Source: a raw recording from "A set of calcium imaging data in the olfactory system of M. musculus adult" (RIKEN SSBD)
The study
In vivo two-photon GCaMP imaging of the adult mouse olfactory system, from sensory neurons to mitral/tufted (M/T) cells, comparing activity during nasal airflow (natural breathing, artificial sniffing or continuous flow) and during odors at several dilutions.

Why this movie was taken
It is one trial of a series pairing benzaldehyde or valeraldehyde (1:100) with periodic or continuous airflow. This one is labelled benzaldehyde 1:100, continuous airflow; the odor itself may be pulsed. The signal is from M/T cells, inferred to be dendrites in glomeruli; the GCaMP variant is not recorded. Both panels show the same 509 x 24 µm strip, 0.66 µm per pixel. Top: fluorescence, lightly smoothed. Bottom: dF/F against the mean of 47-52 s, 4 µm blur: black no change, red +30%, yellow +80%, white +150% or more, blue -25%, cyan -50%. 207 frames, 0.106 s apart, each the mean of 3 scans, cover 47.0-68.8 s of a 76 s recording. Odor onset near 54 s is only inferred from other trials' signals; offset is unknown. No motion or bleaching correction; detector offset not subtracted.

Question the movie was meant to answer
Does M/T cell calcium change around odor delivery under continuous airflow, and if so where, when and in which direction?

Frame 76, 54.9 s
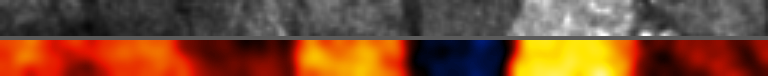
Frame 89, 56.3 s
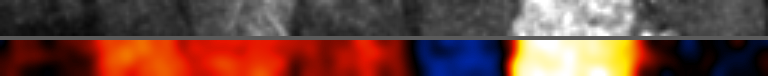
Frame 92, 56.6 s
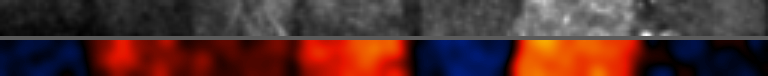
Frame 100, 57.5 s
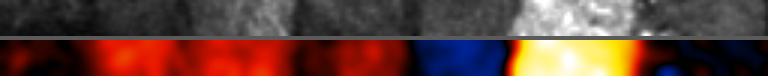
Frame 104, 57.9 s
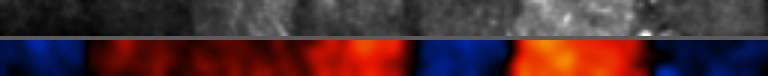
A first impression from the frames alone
The dim central glomerulus crests about a third of a cycle after its strong neighbour. Seen in the frames: when the gap-side glomerulus is in a trough (56.6, 57.9, 58.4, 59.6 s), the dim central stretch is raised, and when the neighbour peaks (56.9, 57.5, 58.1 s) the central stretch is lower. My notes put the lag near 0.2 s of a 0.60 s cycle. They also record that with valeraldehyde, which leaves the neighbour silent, the same glomerulus trails the inner flank by only about 0.03 s. At onset (54.9-55.0 s) both rise almost together, so the lag develops within the response. Inference: odor-dependent timing could come from inhibition by the strong glomerulus, from a weaker receptor match giving later input, or from the central stretch being truncated early in each cycle. The weak crest at 58.8-59.0 s, despite a normal fall next door, argues against simple release from that neighbour's inhibition alone.

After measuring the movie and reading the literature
One glomerulus peaks late for one odor only
In 3 of 3 benzaldehyde recordings of one strip of mouse olfactory bulb, one patch of output dendrites peaked about 0.2 s later in each 0.6 s cycle than a strong responder nearby, while in 3 of 3 valeraldehyde recordings the same patch kept nearly in time with the other responders.

What is not tested comes first. These movies show calcium in output dendrites only. None measures sensory input, blocks inhibition or varies concentration, so the cause of the lag is open. The only test of the strong neighbour as its source was negative.

The strip crosses several glomeruli, the knots where mitral and tufted cell dendrites receive input from the nose. Benzaldehyde drives a 0.60 s rhythm. The first reader said that the dim central glomerulus crests about a third of a cycle after a strong one nearby. That is correct: 195 ± 11 ms by harmonic fit, 176-215 ms by cycle bootstrap, and later in 10 of 10 cycles.

The lag repeats in 3 of 3 benzaldehyde trials (195, 170 and 244 ms). In 3 of 3 valeraldehyde trials the same glomerulus is only 37-48 ms behind the earliest responder. Against a glomerulus that answers both odors, the lag is 138-165 ms with benzaldehyde and -33 to 1 ms with valeraldehyde. All six trials show one field of view, so this is one glomerulus in one animal.

Processing did not make it. Each frame averages three scans, but simulated pulses treated the same way return the true lag with a spread of about 10 ms. Leaving out saturated pixels changes nothing, and subtracting neighbouring signal does not remove it. Smoothing and bleed-through would give a gradient, whereas the phase is flat inside the glomerulus.

The mechanism is inference. Slow decay adds at most a quarter cycle. A fixed late input fits poorly, because the first response is large and crests only 0.11-0.16 s after the neighbour in the three trials. Adapting excitation with pulse-locked suppression would fit. In 2 of 3 benzaldehyde trials activity outlasts its usual time once pulses stop; in the third it does not. Against this, the neighbour's size does not predict the lag by cycle, and the lag is longest where the neighbour is weakest, though airflow differs. The suppressed stretch between them does not follow the lag across trials. Sensory input whose timing changes over the train is nearly as likely.

The nearest paper that I opened, PMC8059884, already reports that one M/T glomerulus can differ in timing between odorants, and PMC6597857 shows it in sensory terminals. The probable source paper is titled for phase coding of odor identity but could not be read. What remains is one clear case in which a nearly prompt first response gives way to late crests. Imaging sensory terminals in the same glomerulus would separate the two main explanations.

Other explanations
1. Odor-specific timing of sensory input, including adaptation or odorant inhibition in the nose: about 42%, not separable from the above here. For: odor-specific timing within a glomerulus already exists in sensory terminals (PMC6597857) and glutamate input (PMC8059884); GABA-B block does not shift timing (PMC8578712). Against: a fixed late input does not fit the nearly prompt first response, but input whose timing changes over the train would.

2. Off or rebound response to the end of each pulse: about 8%. For: crest 0.17-0.26 s after F's (median by trial). Against: it follows a strong on-response. Not testable, because pulse edges are not recorded.

3. Slower calcium decay in D: about 3%. A first-order filter adds at most a quarter cycle (151 ms) in all; the same glomerulus is prompt with valeraldehyde. Decay fits: D 0.25 and F 0.28 s in 41; in 42 and 43 the fits were erratic (D 0.06, 0.14 s).

4. Artefact of imaging, averaging or display: about 2%. See checks in checks.

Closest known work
Nearest: PMC8059884 (opened). Same: the same M/T glomerulus has different inhalation-linked timing for different odorants, peak latencies span 187 ms, and responses change over successive inhalations. Differs: inhalation cycles, not this pulse series. What is left as new: one glomerulus whose first response is nearly on time and whose later crests lag by about 0.14-0.35 s, with one odor and not the other. I read passages, not the whole paper.

PMC6597857 (opened): odor-specific dynamics in the same glomerulus in sensory terminals; M/T diversity exceeds input diversity.

PMC8578712 (opened): GABA-B block changes the size, not the timing, of input.

PMC12236928 (opened): early glomeruli suppress M/T cells of later ones, including with benzaldehyde; two glomeruli swap latency rank between odors. Differs: optogenetic probing, first sniff.

PMC8127944 (opened): M/T glomerular lags to plumes, 130 ± 100 ms; no odor comparison in the passages read.

Iwata et al. 2017: not open, not read.

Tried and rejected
The strong neighbour as source: no cycle-by-cycle relation, and the order across trials is opposite to dose. Release after the last pulse as a rule: 2 of 3. E as a gauge of the suppression: its level does not follow D's lag across trials. Recurrence of the weak 58.9 s crest: not in 42 or 43. Bleed-through, saturation, frame averaging, motion: do not produce the lag. Slow decay: bounded by a quarter cycle; several fits failed or were erratic. Onset half-rise values for F in 42 and 43, and for all regions in 45, picked a later peak and were not used.

